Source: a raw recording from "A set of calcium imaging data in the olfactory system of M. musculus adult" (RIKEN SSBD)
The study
In vivo two-photon GCaMP imaging of the adult mouse olfactory system (sensory neurons, their axon terminals in glomeruli, mitral/tufted cells), comparing activity during nasal airflow and during odors at several dilutions.

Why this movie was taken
It is one of many recordings, a full-field odor trial not chosen for what it shows. Living, tracheotomized mouse; GCaMP3 (brighter when calcium rises) in mitral/tufted cells, probably dendrites in glomeruli (inferred). Odor: para-anisaldehyde 1:100 (dilution from file name). Artificial sniffing, one cycle per 0.6 s (inferred). Odor onset about 55 s, inferred from signal timing in sampled trials of the series, not recorded; offset unknown. Both panels: same 509 x 509 µm field. Left: fluorescence. Right: dF/F against the 48-53 s mean; black no change, red +30%, yellow +80%, white +150% or more, blue -25%, cyan -50%. 88 frames, 0.429 s apart, 3-frame running mean, 39.9-77.3 s of an 81 s recording. No motion or bleaching correction; single sniffs are not resolved, and fast flicker or banding may be aliasing.

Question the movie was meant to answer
Does fluorescence change around the inferred odor time, and if so where, in which direction and for how long?

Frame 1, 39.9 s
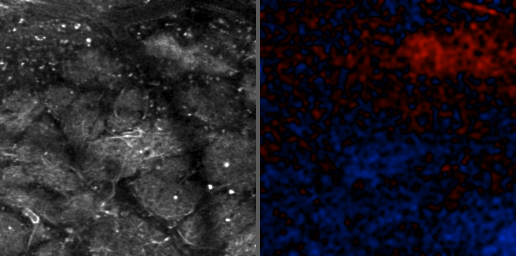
We are looking at the surface of a living mouse's olfactory bulb, where the rounded, fine-textured territories, many roughly 70-130 µm across, are probably glomeruli. From other work, each glomerulus gathers axons of sensory neurons expressing one odorant receptor. Those axons release glutamate onto mitral and tufted cell dendrites, while periglomerular and short-axon cells inhibit the terminals and dendrites. GCaMP3 in mitral/tufted cells therefore reports calcium entering during their depolarization and spiking, probably mainly in dendritic tufts here; the brighter threads crossing between glomeruli are probably dendrites or other labelled processes. Artificial sniffing keeps air moving through the nose, and airflow alone can drive many sensory neurons. Para-anisaldehyde will test which glomeruli add excitation to that drive and which are suppressed.

Odor is not expected for about 15 s, yet the bulb is not uniform. One elongated, bright glomerular territory and its surroundings sit roughly 10-15% above their later 48-53 s reference, while the bright central territory lies about 5% below its own and the glomerulus in the far corner about 10% below. This could be ongoing, airflow-driven activity that differs between glomeruli, caught at different sniff phases as the scan moves down the tissue. This first frame is averaged over fewer raw frames than the rest, which probably makes any sniff pattern stand out more. A single frame cannot establish a rhythm, and none of this is an odor response.

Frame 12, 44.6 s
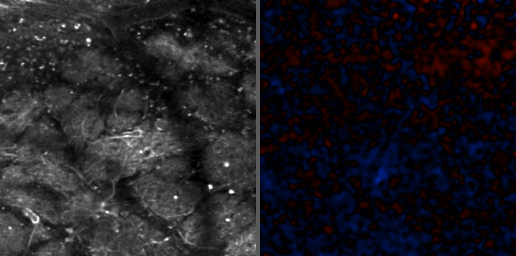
The mitral and tufted cells are still in their pre-odor state, and the pattern at 39.9 s now looks like part of a recurring fluctuation. The elongated glomerular territory loses most of its excess by 40.8 s, regains part of it near 41.6 and 42.9 s, fades at 43.8 s and returns only weakly at 44.6 s. The central territory and the corner glomerulus swing by a similar few percent but often do the reverse, as at 40.8 s, while the large glomerulus bordering the central territory hardly pulses at all.

Peaks roughly 1.5 s apart are what sampling a 0.6 s sniff every 0.429 s would produce, with each scan line catching a different sniff phase; the three-frame averaging also damps this rhythm strongly, so the real swings are larger. The probable source is airflow-driven sensory input that briefly raises dendritic calcium with each sniff, and drives some glomeruli far more than others. In rats, deodorized nasal airflow alone synchronizes many mitral/tufted cells to the breathing rhythm (PMC3027679). Sideways tissue movement is too small to explain it, since the glomeruli hold their positions to well under a micrometer. The opposite signs probably reflect sampling phase, so they are not evidence of inhibition between glomeruli.

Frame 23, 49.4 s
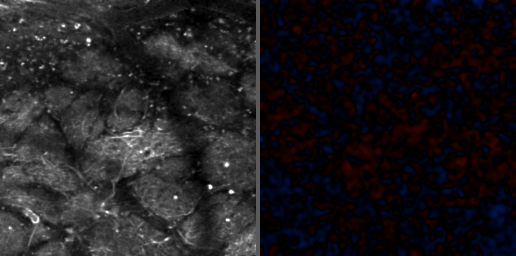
The mitral and tufted cells are still in their airflow-driven pre-odor state, with no sustained rise or fall. The bright central glomerular territory crossed by labelled processes swings most clearly now, together with the corner glomerulus. The central one goes from about 3% below reference at 44.6 s to roughly 4-7% above at 46.3-46.8 s, then about 3% below again at 47.6 s and close to reference by 49.4 s.

The central and elongated territories are both up at 46.3 s but have opposite signs at 47.6 s. This changing relationship fits shifting sniff-sampling phase better than steady inhibition of one by the other. The swing follows the central territory's outline, which favors local neuropil calcium over tissue movement. The quieter map at 49.4 s falls inside the reference window, so it does not show that activity has calmed.

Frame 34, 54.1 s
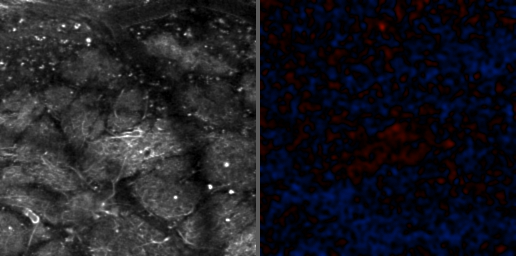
The mitral and tufted cells are still in their airflow-driven state, with no sustained change that would mark odor arrival. Calcium in the central glomerular territory keeps pulsing by a few percent: it rises roughly 4% at 51.1 s together with neighboring glomeruli on one side, falls by 51.9 s, rises more weakly at 52.4 s, dips about 3% at 53.2 s and is up again by about 2% at 54.1 s. These peaks, about 1.3-1.7 s apart, again fit a sniff rhythm sampled too slowly.

At 54.1 s the rise is largely confined to the central territory while many other glomeruli lie slightly below reference. That suggests a stronger airflow-linked dendritic signal there, perhaps from denser sensory input or simply more labelled dendrite. The surrounding dip resembles earlier swings and need not mean lateral inhibition. The elongated glomerulus, mildly up at 51.9 s when the central one is slightly down, again shows shifting phase. Any odor effect must outlast or exceed these pulses.

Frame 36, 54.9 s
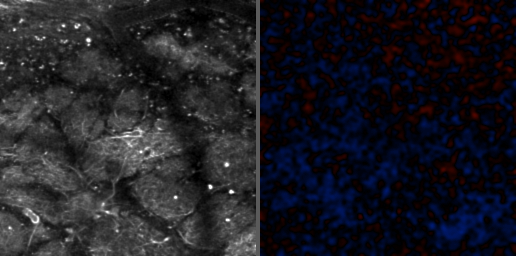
The mitral and tufted cells show no odor response yet, even though the inferred onset is now almost due. The central glomerular territory's rise at 54.1 s is mostly gone by 54.5 s, and by 54.9 s the territory sits slightly below reference. Dendritic calcium there therefore came and went like the earlier pulses, rather than building as sustained odor-driven input would.

As it falls, the elongated glomerulus and tissue around it edge weakly above reference, while glomeruli on the far side of the central territory stay slightly below, most clearly in one patch near the field's edge. This weak gradient crosses glomeruli and the gaps between them, so it probably reflects a changing sniff phase across scan lines, perhaps with some tissue movement, rather than odor excitation in one group and suppression in another. If odor has just reached the epithelium, transduction and GCaMP3's slow rise could still hide it.

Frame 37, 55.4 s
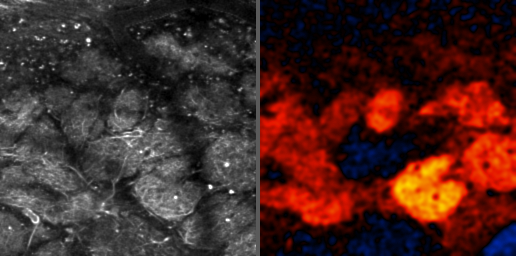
Mitral and tufted cells have begun what is probably their odor response: within one frame interval, calcium rises in some glomeruli but not others. The glomerulus bordering the central territory leads at roughly 55-65% above reference. The one at the field's edge beside it, its neighbor and the small round one ringed by labelled processes gain roughly 30-35%, and several on the opposite side 15-30%, well beyond the earlier pulses. Because the signal fills glomerular outlines, receptor-specific axons are probably releasing glutamate onto dendritic tufts; tissue movement would not respect those borders. Frame averaging blurs the exact onset and speed.

The leader and its neighbor showed almost no airflow pulses, so odor here recruits dendrites that airflow barely drove. The central territory instead dips by only a few percent, within its earlier swings, while a glomerulus in the corner beyond the strongest responder falls about 10%, with a sharp border. Periglomerular or short-axon inhibition, or reduced airflow drive, could explain this, but it must persist to count as suppression. The elongated glomerulus gains less than 10%.

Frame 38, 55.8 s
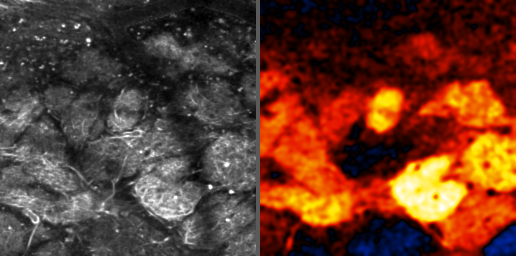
The mitral and tufted cells' odor response is building, and its uneven spread across glomeruli probably reflects how strongly each receptor type binds para-anisaldehyde and how local circuits scale that drive. Dendritic calcium in the leading glomerulus climbs to roughly 100-130% above reference. The field-edge glomerulus, the small round one and the best responder on the opposite side reach about 60-80%. The glomerulus between the leader and the suppressed corner joins later, reaching about 40%. Repeated sniffs probably add glutamate release and spiking, although GCaMP3's slow rise and frame averaging would also stretch a faster onset. Small, constantly bright spots inside the leader change much less than the neuropil around them, as expected if calcium is changing rather than focus.

The central territory is back near zero, with a weak rise of about 10% in the part nearest the small round glomerulus, so there is no case for suppression there yet. The corner glomerulus stays about 10% down, and another beside the leader deepens to roughly 8% below reference. Both are modest, but neither follows its excited neighbors, so odor-evoked inhibition or lost airflow drive is plausible in them. The elongated glomerulus gains a patchy rise, up to about 20%.

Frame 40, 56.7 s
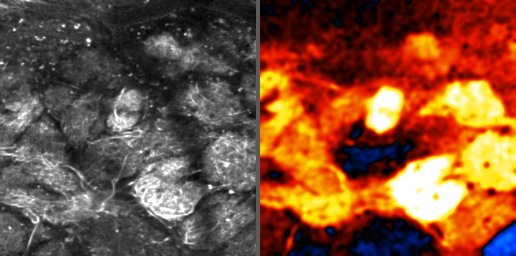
The mitral and tufted cells' odor response is still strengthening and recruiting weaker glomeruli, probably as glutamate release continues across sniffs. The leader reaches the map's ceiling of 150% or more, so any plateau there would be hidden. The small round glomerulus climbs from about 70-80% to nearly 150%, and the field-edge glomerulus and its neighbor reach about 105-120%. That neighbor gains more before 56.2 s than after, suggesting its rise is slowing, and the best responder on the opposite side has already stopped rising at about 80%. The elongated glomerulus now joins clearly, at about 55% in its brighter end and 30% in the other, a weaker or later-building drive. A diffuse rise outside glomeruli may be out-of-focus light or scattered processes.

Suppression becomes distinct in one place. The corner glomerulus falls from 10% to about 25% below reference, strengthening the case for inhibition or lost airflow drive, while the one beside the leader holds at about 8% below. The central territory is mixed: much of it lies from zero to 8% below reference, within its earlier swings, while the part nearest the small round glomerulus is up 15-20%. That rise may be scattered light or a separate glomerulus.

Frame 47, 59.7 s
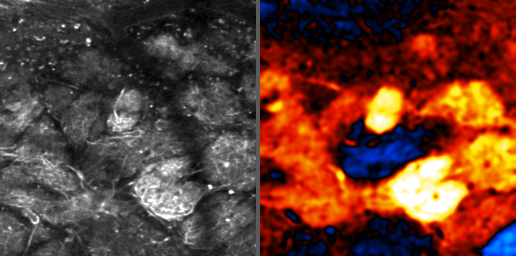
The mitral and tufted cells have passed from a building to a declining odor response, while suppression emerges in the central territory. Dendritic calcium stays near the map's ceiling in the leader, but falls to about 110-120% in the small round glomerulus, 65-75% in the field-edge glomerulus and its neighbor, and roughly 30% or less in the elongated one. The weakest signals and diffuse background drop mostly by 58 s; stronger glomeruli decline more gradually. Receptor adaptation or GABA acting on sensory terminals probably reduces the drive; in mice, habituation to a 30 s odor arises mainly in the sensory neurons (PMC4585128).

The central territory sinks past its earlier swings to about 10-15% below reference, and the suppressed area widens toward the small round glomerulus and the leader as the rise there fades, weakening my suggestion that it holds differently responding glomeruli. The corner glomerulus levels off at about 30% down by 57.1 s and holds. Sustained suppression fits periglomerular or short-axon inhibition, or lost airflow drive, although fading scattered light from neighbors could exaggerate the central deepening. Simple recovery after odor offset is less likely, because suppression is not recovering.

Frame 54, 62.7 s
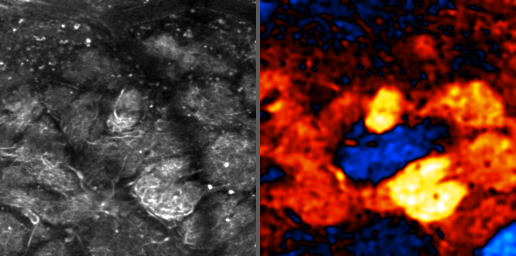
The mitral and tufted cells are losing odor-driven excitation slowly, at a rate that differs between glomeruli. Dendritic calcium in the leader drops below the map's ceiling to roughly 110%, and the small round glomerulus eases to about 85-100%. The field-edge glomerulus falls to about 45%, whereas its neighbor, which started this interval at a similar level, holds nearer 60%. Such unequal fading argues against bleaching or focus drift alone; receptor adaptation and presynaptic GABA probably differ between glomeruli. The decline over several seconds is slower than GCaMP3's usual decay, so some odor drive probably continues.

Suppression persists. It now fills more of the central territory, extending between the leader and the field-edge glomerulus's neighbor, at about 15% below reference, while the corner glomerulus stays near 32% down. The corner also varies by barely 1-3% from frame to frame, where it swung by about 10% before odor. Its airflow pulses have nearly stopped, so the odor state seems to remove ongoing sniff-driven activity there, whether through inhibition or loss of sensory input. The surrounding background is sinking slightly, so less scattered light could explain part of the central spread.

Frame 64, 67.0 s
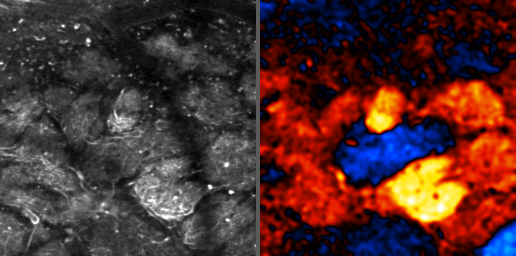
The mitral and tufted cells continue the same slow decline, with no abrupt drop that would mark odor offset. Dendritic calcium eases to roughly 95% above reference in the leader, 60-85% in the small round glomerulus and about 45% in the field-edge glomerulus's neighbor. Small bumps about 1.5 s apart ride on this decline in the excited glomeruli, so odor is probably still drawn in with each sniff while receptors adapt and terminals release less glutamate.

The central territory deepens to about 20% below reference and the corner glomerulus stays near 32%, so suppression has not lifted. These two pulsed strongly with airflow before odor, and now their pulses shrink to roughly a third, just as glomeruli that had little or no rhythm carry it. That points to loss of the ongoing airflow-driven excitation in them. In other work, suppressed calcium in mitral/tufted dendrites nearly always came with reduced glutamate input, leaving little sign of direct lateral inhibition (PMC8059884), but at low calcium GCaMP3 may also miss small pulses.

Within the central territory, a short stretch of labelled process stays weakly above reference, and another along its border stays well above. They are probably dendrites of cells driven by other glomeruli, so suppression seems to belong to the local neuropil. The elongated territory now divides: one part stays weakly raised while its far end sinks to about 5-10% below reference.

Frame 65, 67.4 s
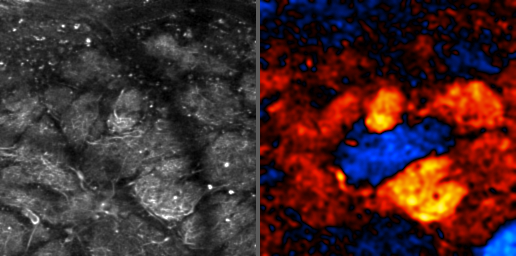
The mitral and tufted cells lose odor-driven calcium faster than during the preceding slow decline, perhaps because drive from the nose has begun to fall. In one frame interval the leader drops from roughly 95% to 60% above reference. The field-edge glomerulus falls from about 35% to 20%, and the opposite side's best responder halves to about 12%. The small round glomerulus and the field-edge glomerulus's neighbor lose much less.

The larger losses lie mainly in territories scanned later in each frame. They could therefore mark the first sign of odor offset, or only a trough in the sniff cycle; persistence will separate these. Focus loss is less likely, because the thin process bordering the central territory keeps its strong rise.

The central territory, about 20% below reference, and the corner glomerulus, near 32% below, barely change. Inhibition or reduced airflow drive has therefore not visibly lifted, even as excitation wanes.

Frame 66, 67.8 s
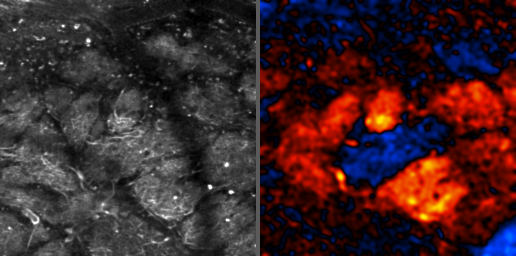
Mitral and tufted cells keep losing odor-driven calcium in the strongest glomeruli, while suppression begins to ease in both the central territory and the corner glomerulus, which together suggest that odor drive is ending. The leader falls further, to roughly 40% above reference, so its drop was not just a one-frame trough. The small round glomerulus now joins, with its weaker half falling from about 55% to 35%, and the field-edge glomerulus's neighbor fades from about 40% to 28%.

The central territory rises from about 18% to 11% below reference and the corner from 32% to 23%. Fading scattered light from their neighbors would push both the other way, so inhibition is probably lifting or airflow drive returning. A step of this size is comparable to the earlier sniff-linked swings, but in the corner it breaks about 10 s of nearly flat suppression.

On the opposite side, the best responder drains to about 4% while the glomerulus beside the small round one edges up to nearly 30%, as the small round one falls on the same scan lines. Scan timing alone cannot explain that; different sniff phases or release from inhibition could.

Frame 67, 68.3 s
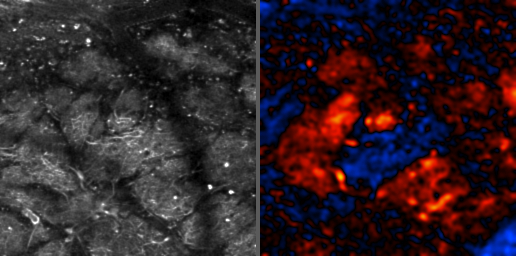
The mitral and tufted cells are losing most of their remaining odor excitation, probably because para-anisaldehyde has stopped driving the sensory axons. Dendritic calcium more than halves in one frame interval across much of the leader, to about 15% above reference. The field-edge glomerulus's neighbor drops to about 8% and the field-edge one approaches reference. A third successive fall in the leader, at roughly the speed expected of GCaMP3 decay, favors odor offset over a sniff trough or slow adaptation.

Strand-like processes in the leader and a process-rich patch in the small round glomerulus stay near 40-50% while the surrounding neuropil fades. Thicker dendrites may clear calcium more slowly, or belong to cells still firing.

On the opposite side the ending is uneven: the best responder and the glomeruli farthest out slip slightly below reference, a broad territory between them keeps about 12%, and the glomerulus beside the small round one holds near 30%. Suppression lifts at the elongated territory's far end and eases to about 9% in the central territory and 18% in the corner, so it is still visible there after much of the excitation has gone.

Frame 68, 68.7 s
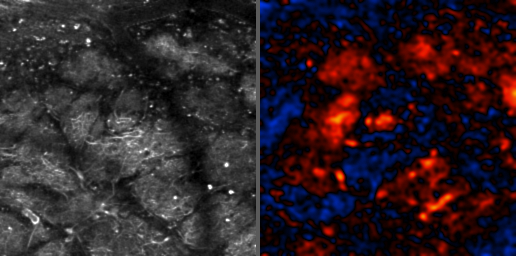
The mitral and tufted cells are now leaving both odor states: excitation keeps draining while suppression lifts, as expected if para-anisaldehyde drive has ended and airflow again dominates. The clearest new change is in the corner glomerulus, which recovers from roughly 18% to 7% below reference in one frame interval. The central territory also eases, to about 5% below. Inhibition there therefore probably outlasted excitation only briefly; returning airflow drive would look the same.

Neuropil in the leader falls to roughly 10% above reference, while its strands still hold about 45%. In the small round glomerulus the weaker half slips slightly below reference, yet the process-rich patch eases only to about 35%, again suggesting slower calcium clearance or continued firing in those dendrites. On the opposite side, one broad territory fades to about 6%, whereas the glomerulus beside the small round one stays near 30%.

The elongated glomerulus instead rises to about 10-15%, perhaps a returning airflow pulse or rebound from inhibition.

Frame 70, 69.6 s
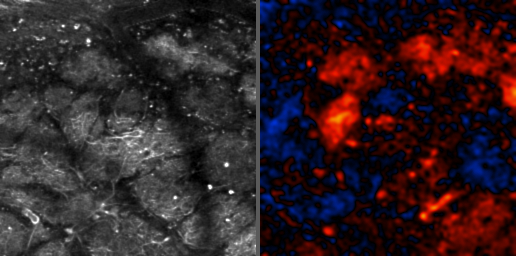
The mitral and tufted cells are now out of odor-evoked inhibition, and some excited and suppressed glomeruli partly trade places. Dendritic calcium in the corner glomerulus climbs from about 7% below reference through zero to roughly 8% above. The weakly excited glomerulus between it and the leader, which had drained almost to reference, rises again to about 14%. The field-edge glomerulus, excited by odor, instead sinks to about 5% below. The two rises suggest returning airflow drive or rebound, and the field-edge dip adapted receptors or lingering inhibition of its terminals. Changes this small are close to the earlier sniff-linked swings, so they must persist to count as aftereffects.

The central territory returns close to reference, so its suppression was reversible rather than bleaching. Leader neuropil also nears reference while its main strand holds just under 40%. The small round glomerulus's process-rich patch now fades to about 23%, favoring delayed calcium clearance there over sustained firing.

On the opposite side the best odor responder lies slightly below reference, but the glomerulus beside the small round one still holds 30-40%. The elongated territory rises further along its length, to about 15-20%, so recovery is not uniform.

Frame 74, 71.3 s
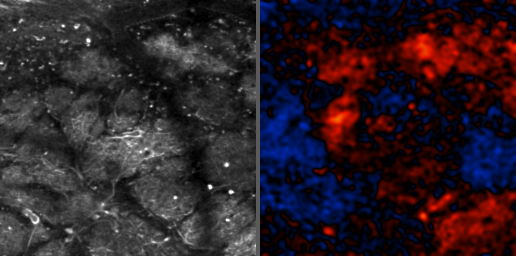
Mitral and tufted cells have stopped their fast recovery, but glomeruli settle at different calcium levels instead of all returning to the pre-odor state. The field-edge glomerulus, excited by odor, stays about 6-8% below reference for the whole interval, and the dip fills its outline. The weakly excited glomerulus between the leader and the corner stays about 11-16% above. Both have now outlasted single sniff swings, so they are probably aftereffects: adapted receptors or lingering presynaptic inhibition in the first, rebound or altered airflow drive in the second. Bleaching or a focus shift alone would not explain such sharply bordered opposite changes. The once-suppressed corner glomerulus itself only fluctuates between zero and about 8% above, so it shows little lasting rebound.

Undershoot does not follow excitation automatically, since the leader stays slightly above reference while its main strand fades to about 25%. On the opposite side, the glomerulus beside the small round one declines slowly to about 20-30%, but the territories beyond it, including the best odor responder, sit more broadly 6-8% below. The elongated territory peaks near 70.0 s at 20-30% and then eases only partly, suggesting a rebound or returning airflow drive.

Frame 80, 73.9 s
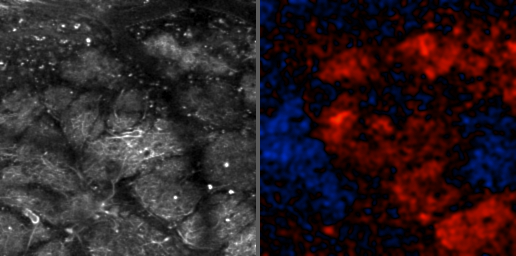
The mitral and tufted cells are back under rhythmic airflow drive, on top of an uneven baseline that relaxes only slowly. Dendritic calcium in the central territory lies about 1% below reference at 71.7 s, rises to about 4-5% above at 72.1 s, sinks to near zero around 73.0-73.4 s and rises again to 6-9% at 73.9 s. The corner glomerulus pulses too, between zero and about 7%. That spacing and size match their pre-odor pulses, so the rhythm that nearly vanished during odor has returned and both have probably escaped suppression.

The aftereffects persist. The weakly excited glomerulus between leader and corner holds at about 12-18% above reference, whereas the field-edge glomerulus stays about 6-8% below, with only a hint of recovery. The small round glomerulus's weaker half also returns to reference. In the leader, the neuropil climbs from about 4% to 10% while the strand fades into it; a renewed rise suggests airflow drive rather than leftover odor calcium.

The elongated territory peaks again at 71.7 s and stays about 12-25% up, so a raised, pulsing baseline fits it better than a single transient rebound.

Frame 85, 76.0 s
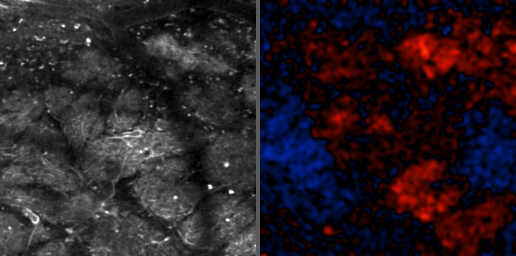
The mitral and tufted cells remain under pulsing airflow drive, and the post-odor baseline is relaxing slowly in most glomeruli. Neuropil across the leader stays about 10-12% above reference, patchily up to 20%. It cannot be lingering odor calcium, which would only decay; renewed airflow input, or inhibition lifting from its tufts and terminals, is more likely. The weakly excited glomerulus between the leader and the corner falls from about 14% to 9%, while the once-suppressed corner glomerulus just pulses around reference. Slow sniff aliasing could shape both.

The central territory falls near zero at 74.7 s, returns to about 7-9% at 75.2 s and fades again, continuing its pulses. On the opposite side, the glomerulus beside the small round one is still up by 17-25% at 75.2 s, then drops to about 10%, perhaps the end of its long tail or just a sniff trough. The field-edge glomerulus stays 6-8% below reference, so its dip has stopped shrinking.

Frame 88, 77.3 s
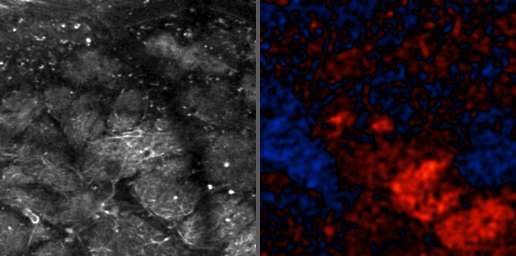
The mitral and tufted cells end the movie under pulsing airflow drive, with glomeruli still at unequal levels about 9 s after the probable odor offset. Dendritic calcium in the weakly excited glomerulus between leader and corner climbs from about 8% to 20% above reference by 77.3 s, and the corner glomerulus goes from 5% below to about 7% above. The leader stays near 12-13% until 76.9 s, then reaches about 20%, while the central territory is up by 5-8%.

The elongated territory does the reverse, falling from about 15% to near reference, partly in the last frame interval. Opposite changes in early- and late-scanned tissue fit shifting sniff phase better than inhibition between these glomeruli. The last frame is probably averaged over fewer raw frames, like the first, so its sniff pattern stands out more, and these final jumps should not be read as new events.

The field-edge glomerulus remains about 6% below reference, as do territories on the opposite side, at 2-8% below. Adaptation or presynaptic inhibition may therefore outlast the odor, but slow baseline drift cannot be excluded.

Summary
Sensory axons carrying one receptor type converge on each glomerulus and excite mitral/tufted dendrites, while local interneurons can inhibit terminals and dendrites. From 39.9 to 54.9 s, dendrites in some glomeruli, chiefly the central, elongated and corner ones, showed small calcium swings, probably airflow-driven sniffs sampled too slowly. By 55.4 s, calcium rose within several other glomerular outlines. The strongest responder reached 150% or more above reference by 56.7 s and then declined slowly, probably through adaptation or presynaptic inhibition. The corner glomerulus fell to about 30% below reference by 57.1 s, and the central territory sank gradually to about 20% below by 67.0 s. From 67.4 to 69.6 s, excitation collapsed and suppression lifted, suggesting odor offset. Glomeruli then settled at unequal, pulsing levels until 77.3 s; the clearest raised patch near the corner lies in the weakly excited glomerulus between leader and corner, not in the suppressed one.

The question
The movie answers this clearly for timing, place and direction at glomerular scale, but only partly for mechanism and exact duration. Fluorescence changes between 54.9 and 55.4 s, close to the inferred onset. It rises in the leader, the field-edge glomerulus and its neighbor, the small round one and several on the opposite side. It falls in the corner and, later, in the central territory (56.7 and 67.0 s). Most changes last about 12-13 s, ending over 67.4-69.6 s (68.7 s). Smaller differences of roughly 5-20% persist after offset, shrinking in some glomeruli. Two repeat trials of the same field show the same responders, suppressed territories, ending and aftereffects, so chance, drift and bleaching are unlikely causes. Without recorded odor timing or a no-odor trial, the link to odor still rests on timing, size and sharp glomerular borders.

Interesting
1. The two clearest suppressed territories are ones that pulsed strongly with airflow before odor, and odor flattens their pulses to about a third; the pulses return after 70 s. The leader, silent to airflow, pulses only during odor. Suppression is therefore probably loss of ongoing airflow-driven excitation, in line with reduced glutamate input under suppressed dendrites in other work (PMC8059884). I am confident of the pattern, which repeats in three trials, but not of its cause; low calcium may also hide pulses. Stopping airflow, imaging sensory terminals and blocking GABA receptors would separate receptor-level from circuit inhibition.

2. Some tissue brightens as odor drive ends: the opposite-side glomerulus beside the small round one rises from about 24% to 30-35% between 67.0 and 69.1 s, and the elongated territory climbs by 15-25%. This could be release from inhibition or returning airflow drive. Both occur in all three trials, so sniff phase alone is unlikely. Varying odor duration with sniff-locked, faster imaging would test whether the rise follows offset.

3. The field-edge glomerulus and opposite-side territories, excited by odor, end about 2-8% below reference, while the leader ends above it. Excitation strength alone does not set the aftereffect; receptor adaptation or presynaptic inhibition may differ. I am fairly sure of the pattern, though the leader's late rise to about 20% is weaker in the repeats, and less sure of its cause. Longer recordings, air-only controls and paired odor pulses would test persistence and reduced responsiveness.

